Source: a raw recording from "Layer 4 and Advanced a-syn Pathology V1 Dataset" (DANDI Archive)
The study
Alpha-synuclein preformed fibrils, which seed Lewy-like aggregates, were injected into mouse primary visual cortex (V1), and neuronal calcium was imaged there in vivo, in layer 4 at 3-6 months after injection and, in other mice, at an advanced stage of pathology.

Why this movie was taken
It is one of many runs collected to follow V1 activity; nobody chose it for what it shows. Live Scnn1a-Cre:GCaMP8s mouse 1152, 4 months after injection; the file does not say whether it received fibrils or was a control. This is a spontaneous activity run, not a visual stimulation run. Two-photon imaging of GCaMP8s, mainly in layer 4 excitatory neurons; it brightens when they fire and does not label aggregates. Left: fluorescence, fixed contrast. Right: same field, dF/F against each pixel's 30th percentile in this clip, 0% (black) to +99% (white); fine speckle is noise, embossed edges are tissue motion. Raw rate 10 Hz, 4 frames averaged, so 0.4 s per movie frame and brief events are blurred; 150 frames, 0 to 59.6 s, an excerpt (raw frames 480-1079 of 3000). Rigidly aligned, smoothed, downsized; bleaching not corrected. Spatial scale not recorded; the picture may be rotated or mirrored.

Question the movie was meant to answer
What spontaneous calcium activity do the labelled neurons in this field show, where and when, and how is it related between cells?

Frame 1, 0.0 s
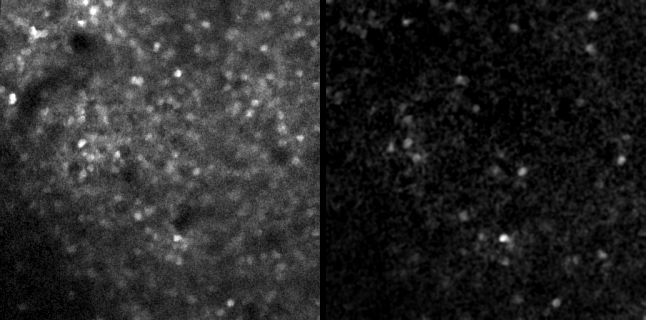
Layer 4 of mouse V1 is the main cortical target of visual thalamic input, and its excitatory neurons pass that drive to each other through recurrent synapses and on to the upper layers. In these Scnn1a-Cre cells, spikes open voltage-gated calcium channels, and GCaMP8s brightens as it binds the calcium that enters, then dims as calcium is cleared. Without a visual stimulus, firing should reflect ongoing thalamic and cortical input and the animal's state, so the run tests which cells fire spontaneously and whether they do so together. Seeded alpha-synuclein could alter that balance, but this mouse's treatment is unknown and aggregates are unlabelled.

The network is now in a sparse, low-activity state: of the many small, packed somata, roughly twenty stand above their own baseline, scattered among silent neighbours. The strongest response is in a cell beside a dark gap, probably a blood vessel's shadow, and a loose group of moderately active cells lies in the brighter patch of tissue. Several of the brightest somata, including one near the field's edge, show little dF/F, so their brightness probably reflects high indicator expression or steadily raised calcium rather than a transient now. One frame cannot show whether the active cells began firing together.

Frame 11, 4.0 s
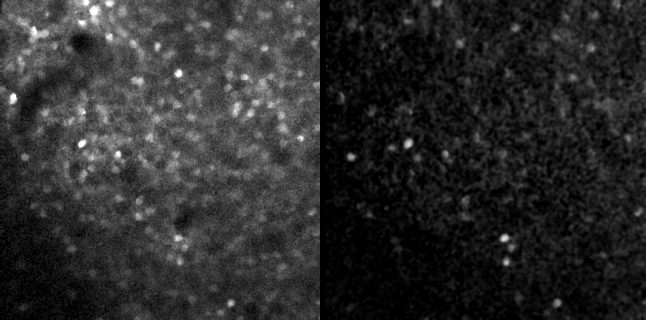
The layer 4 network stays sparse, but the set of active cells turns over one by one rather than in a population burst. A cell that was responding near the middle of the field fades over about 3 s, while two neighbours away from it peak together near 0.8 to 1.2 s and have largely dimmed by 3.2 s. Meanwhile a soma in the brighter tissue climbs to one of the strongest signals, and a nearby cell and one nearer the dark margin come on from about 2 s.

The soma beside the presumed vessel shadow and one near the field's edge stay raised throughout. GCaMP8s normally dims within about a second of isolated spikes, so these cells are probably firing repeatedly. The former nevertheless sags by about half between 0.4 and 3.2 s before partly recovering. Just below it, a second soma, weakly active from the start, roughly doubles its signal at 2.4 s, during that sag. The two are therefore active together but change in opposite directions at first, which gives little support to shared drive or local excitation between them.

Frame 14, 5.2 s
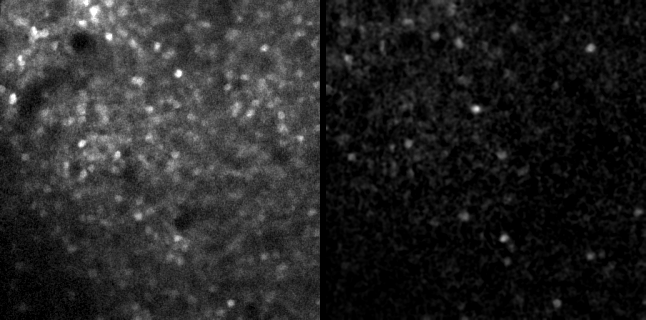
Layer 4 keeps handing activity from cell to cell, still without a population burst, and one cell fires again. A soma near mid-field, one of the two neighbours that peaked near 1 s, is low at 4.0 s and climbs to the strongest response by 5.2 s. GCaMP8s rises well within one of these frames after a spike, so this climb over about 1.2 s probably reflects several spikes adding up. Its earlier partner stays quiet, so their first joint peak was not an obligatory pairing. A distant soma toward the field's edge strengthens more gradually, and a couple of others come on weakly.

Meanwhile the strong soma in the brighter tissue and a neighbour across from it fade, as expected when firing slows and calcium is cleared. Beside the presumed vessel shadow, the lower soma dims almost to background while the upper one weakens but persists, so their overlap was only partial.

The diffuse signal on one side also falls, perhaps from less neuropil activity, but tissue movement around 4.4 s makes a focal-plane shift equally plausible.

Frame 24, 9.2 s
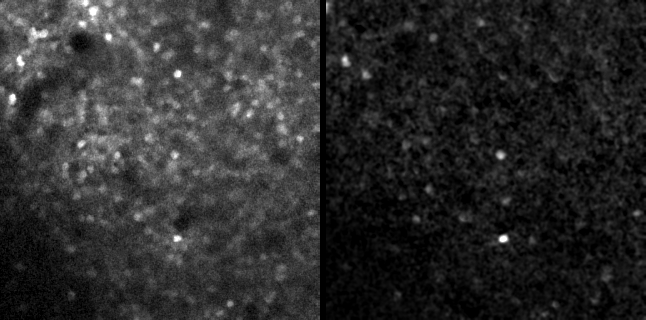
Activity in layer 4 concentrates into a few cells with long responses, while most labelled neighbours stay quiet. The soma beside the presumed vessel shadow, weakened at 5.2 s, rebounds by 6.0 s and holds the strongest signal through 9.2 s. A second soma, between it and the mid-field cell, builds more slowly to about 7.2 s and stays high. GCaMP8s would dim between isolated spikes, so both are probably firing repeatedly, though impaired calcium clearance could also prolong the signal. Their staggered rises fit a shared shift in input but do not show that one drives the other.

The mid-field soma instead decays over about 3 s, slower than the indicator alone, so its firing probably tapers off. A distant soma near the field's edge also fades after about 6 s. Near the dark margin, one soma strengthens gradually and a neighbour joins from 7.2 s, another partly overlapping pair. The faint field-wide rise at 9.2 s resembles earlier background fluctuation and is not yet evidence of a population event.

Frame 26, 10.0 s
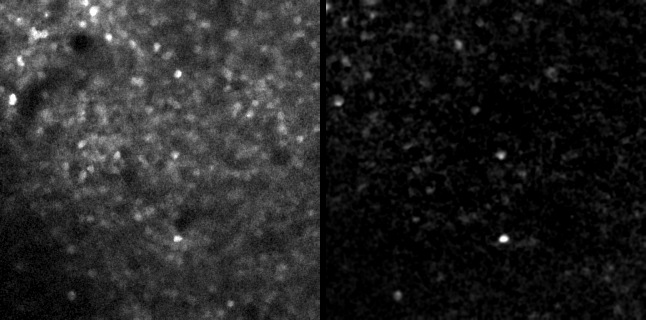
Layer 4 keeps its sparse firing and swaps members again. The soma beside the presumed vessel shadow holds the strongest signal, so it probably keeps firing, while the second long responder closer to mid-field dims slightly, as though its firing is starting to slow. Elsewhere, a soma in the dim tissue, faint at 9.2 and 9.6 s, brightens clearly by 10.0 s. Another above mid-field comes on weakly at 9.6 s and persists, and a third, farther up, stands out at 10.0 s. These onsets are scattered and fall within less than a second of one another, too few and too weak to show a shared drive.

Two somata close together in the brightest tissue fade instead. A very bright soma at the field's edge gains dF/F, though a small tissue shift could contribute to both changes.

The diffuse rise at 9.2 s reverses by 10.0 s without widespread somatic recruitment, which argues against a population burst; neuropil activity or movement could explain it.

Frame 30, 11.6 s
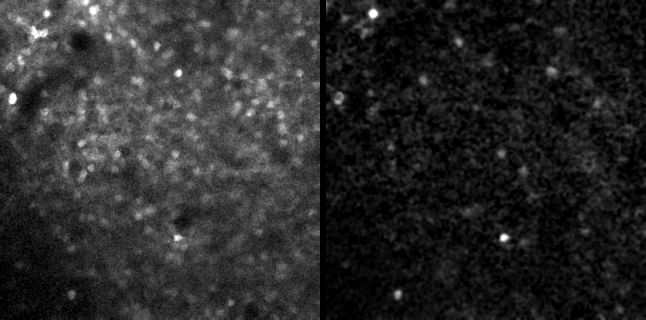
Layer 4 recruits one cell abruptly while its long responders diverge. A soma in the brightest tissue near the field's corner, only faintly raised from 9.6 to 10.0 s, is strongly active by 10.4 s and stays so through 11.6 s. That jump, within one frame, suggests a short burst of spikes after weaker firing, and the plateau suggests continued firing. Its nearest neighbours show only weak signal, so it was not part of a strong local burst.

The soma beside the presumed vessel shadow still holds its response, but the other long responder falls to about half over 1.6 s and levels off, so their strong shared period was temporary. As it weakens, a nearby soma comes on weakly from 10.4 s and persists; succession alone does not show a connection.

From 11.2 s a diffuse rise returns, mostly on one side, and two somata there brighten by 11.6 s. Shared input to the neuropil could explain this, but the ring now outlining the very bright edge cell suggests a tissue or focus shift.

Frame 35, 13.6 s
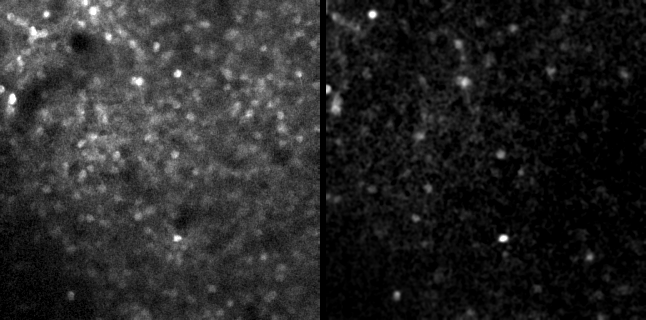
Layer 4 hands activity to a new cell in the brighter tissue while its most persistent responders continue. This soma, not clearly active at 12.4 s, comes on weakly by 12.8 s and climbs to one of the stronger signals by 13.6 s, probably because successive spikes load calcium faster than it is cleared. A neighbour active through 12.4 s fades as it rises, but the brief overlap does not show a connection. A distant soma in the dimmer tissue also stands out by 13.6 s.

The corner cell recruited at 10.4 s and the soma beside the presumed vessel shadow stay strong, so both probably keep firing.

The two somata that brightened amid the diffuse rise at 11.6 s diverge: one is lost by 12.8 s, the other dims slowly. That side darkens by 13.6 s while the opposite side gains streaked signal and another bright cell slides into view, so tissue movement probably explains much of this diffuse change.

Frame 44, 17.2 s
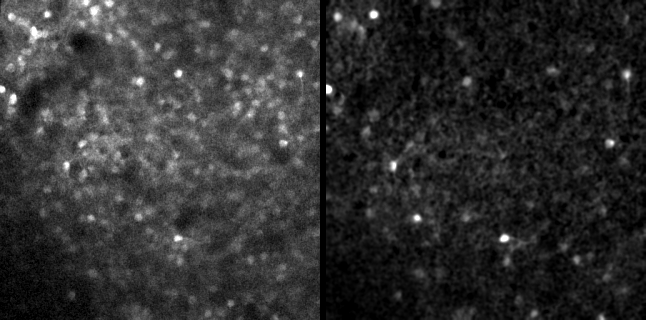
Layer 4 ends this interval with its nearest approach so far to a coordinated event. Between 16.8 and 17.2 s, one soma at the edge of the brighter tissue switches from baseline to strong signal as another, far across the field, more than doubles a weak one. A third near the far cell, already moderately active, brightens too, and another that began rising by 16.8 s strengthens. Shared thalamic or cortical input could explain this timing, but so few cells could coincide by chance, and the whole field brightens by about a tenth at 17.2 s.

Thin processes now show signal beside three responders, including the persistent soma by the presumed vessel shadow. These are probably dendrites filling with calcium as spikes travel back into them, though a small focus shift could also reveal them.

Before that, a smaller group came on almost together: between 14.0 and 14.8 s a corner neighbour jumped to strong signal while three others, below the brighter tissue and far across the field, climbed over two or three frames. They then separated, the soma below the brighter tissue fading after 16.0 s and the corner neighbour dimming but remaining active. The strong cell from 13.6 s declined gradually, and the corner cell stays high.

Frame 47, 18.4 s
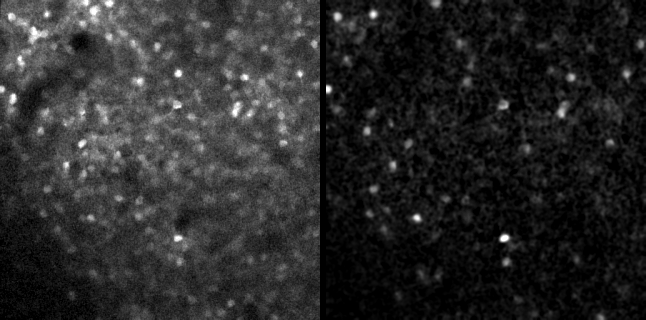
Layer 4 lets part of the 17.2 s event subside while recruiting a different, looser and larger set, so the number of clearly active cells roughly doubles by 18.4 s. The far cells weaken from 17.6 s, while the edge cell holds until 18.0 s and then drops, so their firing did not end together; the responder below the brighter tissue stays strong.

Between that far group and mid-field, one soma comes on weakly by 17.6 s and holds, two near it join abruptly at 18.0 s and strengthen or stay strong, and two more stand out by 18.4 s, one of them at mid-field. This staggered recruitment could reflect shared input or recurrent excitation, but most surrounding cells stay quiet. Small cells in and below the brighter tissue also strengthen.

The soma beside the presumed vessel shadow keeps its strong signal. Faint traces of its process and of the edge cell's linger at 17.6 s and are nearly gone by 18.0 s. A brief dendritic calcium signal, or a return of the focal plane, would both look like this.

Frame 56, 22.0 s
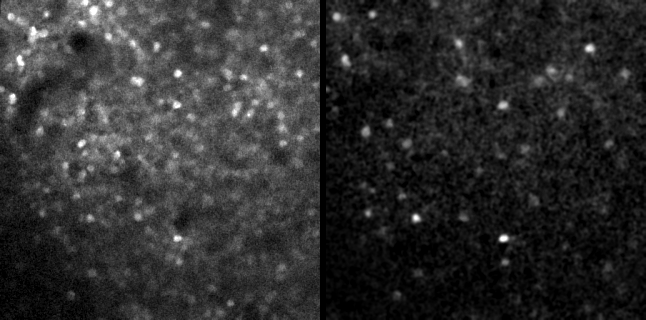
Layer 4 stays in a comparatively busy phase, with a shifting set of about twenty clearly active somata near 20 to 21 s, before some responses fall away by 22.0 s. The mid-field soma, already moderately active at 18.4 s, reaches one of the strongest signals by 18.8 s, holds it through 21.2 s and dims by 22.0 s, so it probably fired a sustained train and then slowed. Another soma across from it peaks near 20.0 s and fades, while a close pair beside that cell weakens steadily. These offset time courses favor separate spiking histories over one shared burst. The soma beside the presumed vessel shadow and one below the brighter tissue stay strong throughout, and several moderate responses persist in the brighter tissue.

From 20.8 s a new soma farther out comes on, and it is strong by 22.0 s. Several somata and fine processes between it and mid-field brighten from 21.6 s, amid a diffuse rise at 22.0 s. Shared input reaching both neuropil and somata could produce this, but earlier diffuse rises reversed quickly or coincided with movement, so a focus shift remains plausible.

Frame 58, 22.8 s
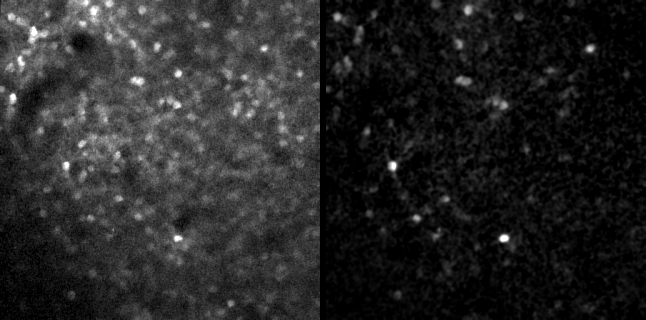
Layer 4 does not build the group that seemed to be forming at 22.0 s into a population event. The diffuse signal peaks at 22.4 s and falls abruptly by 22.8 s, and the somata and fine processes that had brightened between mid-field and the far cell mostly fade with it, while the far soma itself stays strong. This again argues against a sustained network burst. Doubled signals around bright cells near the field's corner suggest tissue movement, which could contribute to the loss.

Recruitment shifts to separate cells. The soma at the edge of the brighter tissue that fired at 17.2 s, nearly silent at 22.0 s, returns at 22.4 s and is among the strongest by 22.8 s, probably as successive spikes add calcium, while most of its neighbours stay quiet. Another, near the field's edge, strengthens over the same 0.8 s. The mid-field soma continues to dim as an adjacent one becomes visible, too briefly to suggest coupling.

The long responder below the brighter tissue weakens, so its firing has probably slowed, whereas the soma beside the presumed vessel shadow stays strong.

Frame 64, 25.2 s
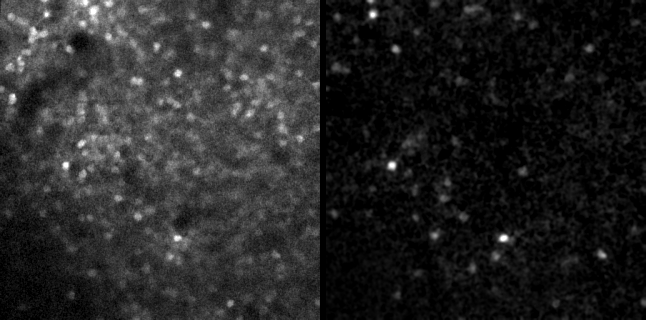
Layer 4 keeps replacing its active cells one at a time. A soma in the bright corner jumps from weak to strong between 22.8 and 23.2 s, holds for one more frame, then decays almost to background by 25.2 s. That fast rise and smooth fall fit one short burst followed by calcium clearance, unlike the long plateaus of other cells.

The soma at the edge of the brighter tissue peaks near 23.2 s, when thin processes radiate from it, then stays close to that level. One process runs along the same course as at 17.2 s, when this cell was also beginning to fire, which favors dendrites filling with calcium, although its loss by 23.6 s leaves a brief focus shift possible.

The mid-field cells and the far soma fade gradually. Meanwhile one soma near the dark gap in the bright corner builds to 24.4 s, another nearby, active since 10.4 s with dips, strengthens again from 24.4 s, and a distant one in dimmer tissue strengthens from 23.6 s. Their mostly staggered onsets argue against a common trigger. Beside the presumed vessel shadow, the upper soma persists, and a soma below it comes on weakly at 25.2 s; it sits beside, and is distinct from, the lower cell that was active near 3 s.

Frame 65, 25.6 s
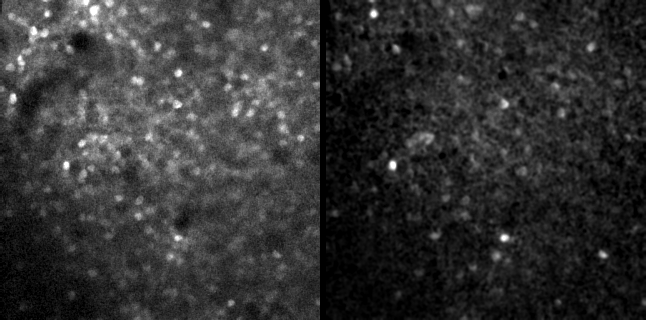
Layer 4 shows a diffuse rise at 25.6 s, strongest through the upper and middle parts of the field, while clear somatic recruitment stays limited. The mid-field soma that fired from 18 to 22 s, silent at 25.2 s, switches on again within a single frame, consistent with a short burst of spikes. About five others, two of them farther across, come on more weakly, and signal strengthens in a patch among the packed somata of the brighter tissue.

A common input, or a change in the animal's state, could raise calcium in the neuropil while driving only these few cells past threshold. Silent somata and the tissue around them, however, brighten by the same fraction, about a tenth, so the rise itself is not selective and could include a focus change. A bright soma near the new responder stands out as a dark spot because it gains about as much light as its surroundings on a much higher baseline, so its fractional rise is small; that does not show its firing fell.

The soma beside the presumed vessel shadow weakens slightly but persists, as does the distant cell in dimmer tissue. One of the bright-corner somata fades.

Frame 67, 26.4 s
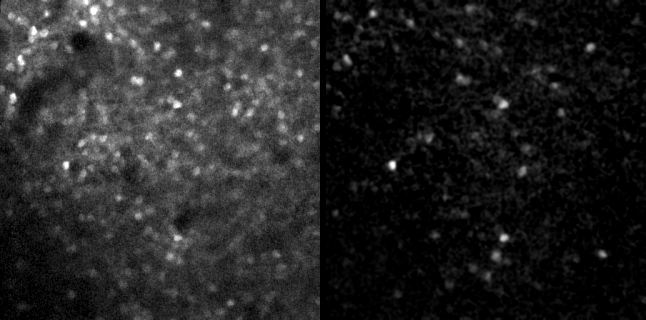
Layer 4 lets the diffuse rise fade by 26.4 s while most of its clear somatic responses continue, so it again fails to become a population burst. The soma that switched on at 25.6 s climbs to a peak at 26.0 s, then dims slightly, which fits a few more spikes adding calcium before firing slows. A close pair beside it and a soma toward mid-field grow clearer as the background falls. Such local activity could reflect shared input, but most neighbours stay quiet.

The patch in the brighter tissue fades, while the strong soma at its edge persists. Beside the presumed vessel shadow, the upper soma stays active but has lost about a third of its peak signal, the one that appeared below it at 25.2 s remains moderate, and a third just below comes on weakly from 26.0 s. Three neighbours now overlap, but the first is declining as the others appear, so they do not share one time course.

The bright soma that looked dark at 25.6 s blends in again as the haze clears, as expected if only the background had risen around it.

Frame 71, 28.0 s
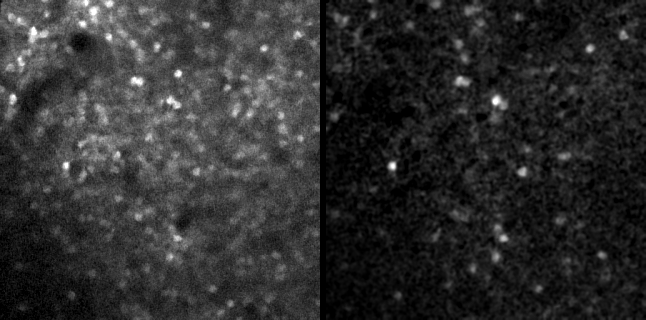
Layer 4 passes strong activity between two touching somata. One of them, the mid-field cell that switched on at 25.6 s, dominates through 27.2 s. Its neighbour climbs, matches it at 27.6 s and jumps to be clearly stronger by 28.0 s as the first dims. The opposite changes, with both cell bodies still visible, fit one train of spikes building while another slows better than simple movement does. Shared input or a local connection could explain the overlap, but one handoff cannot tell them apart.

The close pair nearby and a soma across mid-field also strengthen, and two somata farther out stand out at 28.0 s. Beside the presumed vessel shadow, the long-lasting soma weakens through 27.6 s, to less than half its plateau, and then partly rebounds at 28.0 s, so its firing probably slowed and picked up again; another just above it appears from 27.6 s. The soma at the edge of the brighter tissue stays strong.

A diffuse rise returns from 27.6 s and lifts silent cells and neuropil alike, so the weakest late onsets are uncertain.

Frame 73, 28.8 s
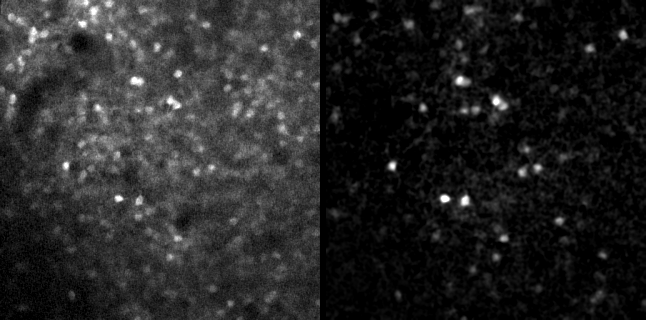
Layer 4 makes its largest coordinated recruitment so far. Between 28.0 and 28.8 s about fourteen separate somata, spread across much of the field, come on or strengthen sharply, and the number clearly active nearly doubles to about twenty. That is more than these cells' own firing would be expected to align by chance, so a common thalamic or cortical drive, or a change in the animal's state, is probable. It remains a minority of the labelled neurons. The responses hold as the diffuse signal falls, so haze does not explain them.

The strongest members are two neighbours between the brighter tissue and the presumed vessel shadow, near baseline at 28.0 s and among the brightest by 28.8 s. One leads slightly, and the other first shows as an outline, as expected if GCaMP8s fills the cytoplasm but not the nucleus. A local connection could help align them, but 0.4 s frames cannot decide.

A soma beside the mid-field responder emerges by 28.8 s, and two small cells near the touching pair become distinct. In that pair, the stronger cell stays high and its neighbour partly recovers. The long-lasting soma beside the vessel shadow holds a reduced signal, while the weak cell above it fades after 28.4 s, partly with the haze.

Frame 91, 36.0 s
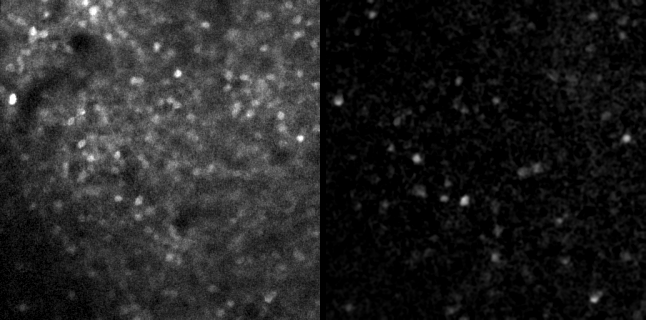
Layer 4 sustains its active phase for several seconds and then drains into a quieter state, with about twenty clearly active somata still present at 31.2 s but only about seven by 36.0 s. The touching pair and the close pair beside it fade in steps, the weaker partner in each first, and the soma at the edge of the brighter tissue halves by 31.2 s and is faint by about 33 s. The two mid-field neighbours reach a joint plateau near 31 to 32 s, then dim side by side. GCaMP8s alone would dim much faster, so firing probably tapers, perhaps because shared drive or the animal's state changes; slow focus drift could add to it.

The two somata recruited together at 28.4 s separate: one holds its peak to about 33 s and then declines to weak signal, while the other falls earlier, dips near 35 s and recovers by 36.0 s. Their shared start did not fix their later firing, and drift alone would hardly split such close neighbours.

New responses are staggered. The bright-corner cell first recruited at 10.4 s fires strongly again from 31.2 to about 33 s, a distant soma comes on from 31.2 s, one in the brighter tissue from about 32 s, and one at the far edge is weak by 33 s and strong by 36.0 s. The very bright opposite-edge cell also rises, though its crescent-shaped signal suggests movement contributes.

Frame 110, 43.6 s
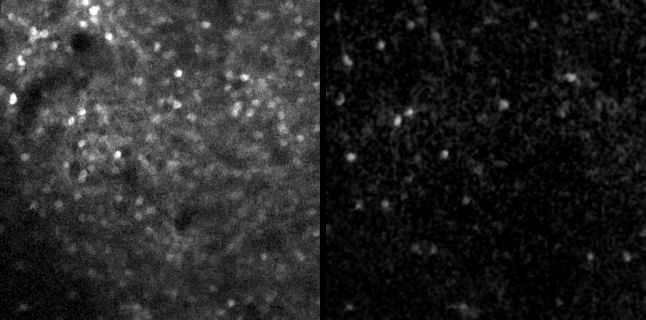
Layer 4 stays sparse while activity passes to new cells, then recruits a scattered group by 43.6 s. The strongest soma at 36.0 s holds until about 40 s and fades almost to background. In the bright corner, a soma switches on between 37.2 and 38.0 s and decays over the next 5 s, too slowly for GCaMP8s alone, so its firing probably tapers. Two somata near the field's edge brighten with it, and from 38.0 to 38.8 s a thin process arcs between them and the corner cell, appearing as the somata become active and fading while they stay bright. It is probably a dendrite or axon filling with calcium; which cell owns it is not clear. Several distant somata come on by 38.8 s too, though so few could coincide by chance. Near mid-field, one soma peaks near 37.6 s and fades as its neighbour, the recurring mid-field cell, jumps at 38.8 s and peaks at 39.2 s.

Between 42.4 and 43.6 s, two adjacent somata in the brighter tissue come on strongly, with others toward opposite sides of the field. Shared input could align them, but one of the pair was active at 37.2 s without its partner, which argues against obligatory coupling. The background rises too, and the edge cell's crescent-shaped signal indicates movement, so the weaker onsets are uncertain.

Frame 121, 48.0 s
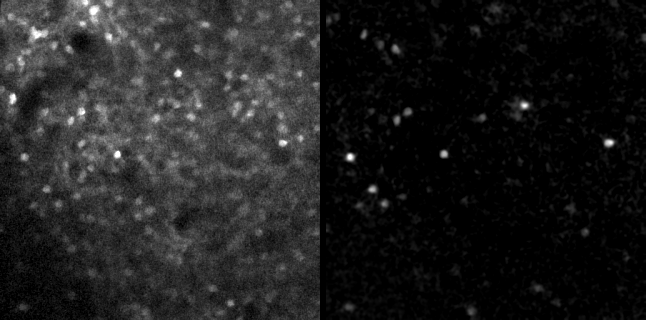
Layer 4 splits the scattered group of 43.6 s into cells with different fates. The mid-field soma and one farther across fade first. The adjacent pair in the brighter tissue peaks near 44 to 45 s and then dims slowly, its two members alternating slightly in strength but both still visible at 48.0 s. Two other members instead keep building: a soma in the dimmer tissue rises in steps to be among the strongest by 48.0 s, and a bright soma in the brighter tissue also strengthens. Shared input could have started the group, but each cell then keeps its own firing pattern.

New responses build at very different speeds. One soma far across the field emerges weakly at 44.0 s and climbs to one of the strongest signals by 48.0 s, probably through sustained or accelerating firing. Another between it and mid-field jumps from faint to strong after 47.2 s, more like a burst; the weak signal around it could be dendrites or neuropil. Below the brighter tissue, one soma peaks near 45.2 s and fades before its neighbour strengthens by 48.0 s, while a bright-corner cell peaks near 46.4 s. The strongest responses grow as the diffuse background falls, so a field-wide brightening cannot explain them.

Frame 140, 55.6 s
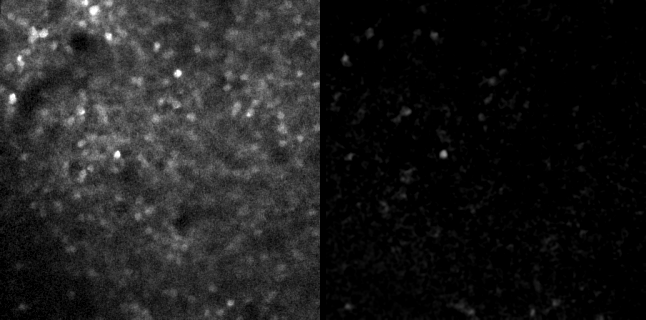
Layer 4 falls into its quietest state of the excerpt so far, as nearly all the strong responses of 48.0 s end and few cells replace them: about ten somata are clearly active at 48.8 s and at most one from 52.8 s. The burst-like cell goes first, faint by 50.4 s. The strong far soma and one on the opposite side of the field decline slowly to about 50.4 s, then dim together to weak signal by about 53 s. Their parallel fall could reflect a shared loss of thalamic or cortical drive, or a change in the animal's state, though two cells could match by chance. The decay outlasts GCaMP8s, so firing probably tapers.

Replacements are brief. A soma farther out peaks near 48.8 s, the bright-corner cell that fired at 38 s responds again near 49.6 s, and another toward mid-field appears weakly around 49.6 to 50.8 s. One long-lasting bright soma weakens from 49.6 to about 52.4 s but rebounds by 54.0 s and is the strongest at 55.6 s. That recovery, with other somata still sharp, argues against bleaching or focus loss alone. Weak signals return in the bright corner and the adjacent pair, too faint to call recruitment.

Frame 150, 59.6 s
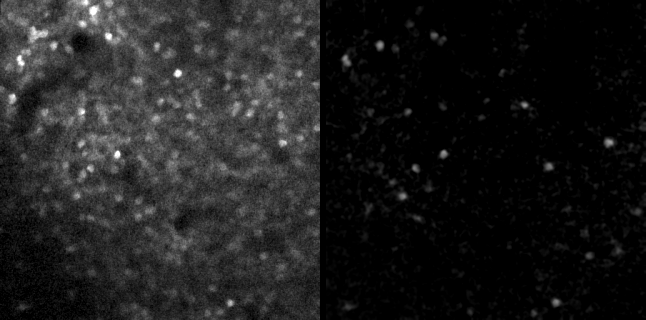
Layer 4 climbs out of its brief lull in two steps. From 56.4 to 57.6 s, a soma near the dark gap in the bright corner builds to a strong, lasting signal. Two well-separated somata across the field rise together and then weaken by about half, and another near the field's border builds more slowly and stays high. The faint diffuse rise then could reflect shared input, or only focus.

Between 58.8 and 59.6 s, three scattered somata in the far half go from near baseline to strong as two close neighbours in the brighter tissue, dim at 58.4 s, recover. A corner soma that had been weak beside the bright-corner responder also climbs to one of the strongest signals by 59.2 s. Background is low, so a field-wide brightening cannot explain these onsets. Shared thalamic or cortical drive could, but the excerpt ends before their decays can be compared.

The long-lasting soma stays active, somewhat weaker. Across this minute, activity has been sparse, with mostly staggered turnover and a few brief co-activations, the largest of about fourteen cells near 28.8 s, never a burst of the whole population; none of this identifies an effect of alpha-synuclein.

